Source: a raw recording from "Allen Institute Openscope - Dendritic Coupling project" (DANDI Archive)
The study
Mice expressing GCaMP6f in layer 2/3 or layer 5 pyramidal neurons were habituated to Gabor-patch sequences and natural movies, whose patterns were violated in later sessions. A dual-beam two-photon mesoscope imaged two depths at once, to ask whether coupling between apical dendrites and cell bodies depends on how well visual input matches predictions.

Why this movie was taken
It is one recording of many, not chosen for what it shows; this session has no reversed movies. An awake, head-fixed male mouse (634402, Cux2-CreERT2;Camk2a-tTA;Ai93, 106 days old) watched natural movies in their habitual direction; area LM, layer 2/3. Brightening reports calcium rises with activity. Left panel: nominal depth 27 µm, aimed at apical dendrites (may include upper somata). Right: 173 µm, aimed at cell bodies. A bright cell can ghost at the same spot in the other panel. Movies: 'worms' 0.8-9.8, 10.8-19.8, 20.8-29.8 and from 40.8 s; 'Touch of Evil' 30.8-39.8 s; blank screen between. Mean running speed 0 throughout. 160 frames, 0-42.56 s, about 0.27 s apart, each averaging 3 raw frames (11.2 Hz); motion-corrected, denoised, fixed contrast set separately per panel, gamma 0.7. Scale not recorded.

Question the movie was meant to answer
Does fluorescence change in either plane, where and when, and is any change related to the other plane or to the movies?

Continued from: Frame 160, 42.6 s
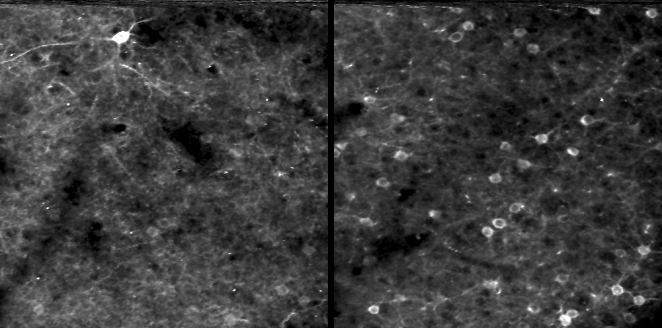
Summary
Layer 2/3 pyramidal neurons carry spikes from soma into dendrites, while tuft branches can also generate local calcium events. GCaMP6f reports both as a fast brightening and slower decay. Here activity was sparse but partly repeated. After the onsets of the first 'worms', the third 'worms' and 'Touch of Evil', the same structures lit in a similar order: the elongated deep soma (1.9-2.0 s in), the lower-left cell of the deep central pair (from about 3 s), an upper-left shallow branch (peak 5.1, 4.9 and, weakly, 4.0 s), a shallow process near the upper edge (6.7-7.0 s) and, as the screen went blank, a shallow process at the lower-right edge (from 9.9, 30.0 and 40.2 s). The second and fourth 'worms' lacked the early events; instead the upper soma climbed slowly and burst 1.8 s in (12.6 and 42.6 s), filling its visible dendrites. Other activity kept no such timing: the left-hand deep cell fired at 0.3, 16.9, 18.5 and 20.3 s, twice on a blank screen. Dendrites generally dimmed before somata, fitting faster clearance from thin processes, though display clipping exaggerated the difference.

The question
The movie answers this partly. Fluorescence clearly changes in both planes, in single cells and branches. The diffuse neuropil of both planes also swings together without lag, by up to about 15% in the shallow plane, which could be shared activity, crosstalk or background. It dips slightly after each onset in the shallow plane, but ongoing swings are as large.

The relation between planes is not resolved. Same-spot pairs look like ghosts: the upper soma's deep ring strengthens when it bursts, and the central cell's shallow ring flares with it. Branches without a deep match have no traceable parent soma, and none follows a deep soma consistently: the forked process at 34.3 s lit with one of the central cell's bursts only, and the left-edge segments with one of three bursts of the elongated cell. Shared timing to the stimulus can make soma and branch coincide without coupling.

The relation to the movies is stronger. The activity pattern of the first showing correlates with the third at 0.42, and at no more than 0.06 when the two are shifted in time. But grouping does not follow title: 'Touch of Evil' resembles the first and third 'worms' (0.16 and 0.21), and the second resembles neither. Activity is time-locked to trial onset; what distinguishes the trials is not visible here.

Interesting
First, why do trials fall into two patterns that ignore the titles? Internal state could gate which cells respond, the clips could share timing or luminance features, or the listed titles may not match what was shown. Two other recordings, one from the same mouse and one from another, also have onset-locked patterns that recur across different titles (0.42-0.43) but not across some same-title repeats (about zero). Confidence is high for the recurrence and low for its cause. A photodiode and saved stimulus frames, with pupil records and many repeats, would test it. In V1, others find movie-evoked episodes precise in time but variable in gain across weeks [PMC8397750].

Second, the lower-right shallow process switched on after three of four movie ends, and the compact deep structure flashed just after three of five onsets (11.0, 31.1 and 41.0 s), each time following it. They might signal offset and onset, or be the tail of the same sequence. Confidence is moderate; varying movie and blank durations would separate these.

Third, scattered processes near the shallow lower edge rose and fell together around 15.0-16.1 s without a deep soma flashing. They could be one tuft whose soma lies outside the imaged plane or field, a local dendritic spike, or axons with shared input. In layer 5 of V1, almost all tuft events also appear in the soma [PMC6974354], which favours an unseen parent if layer 2/3 behaves alike. Sparse labelling and a structural stack to trace the parent soma would decide.

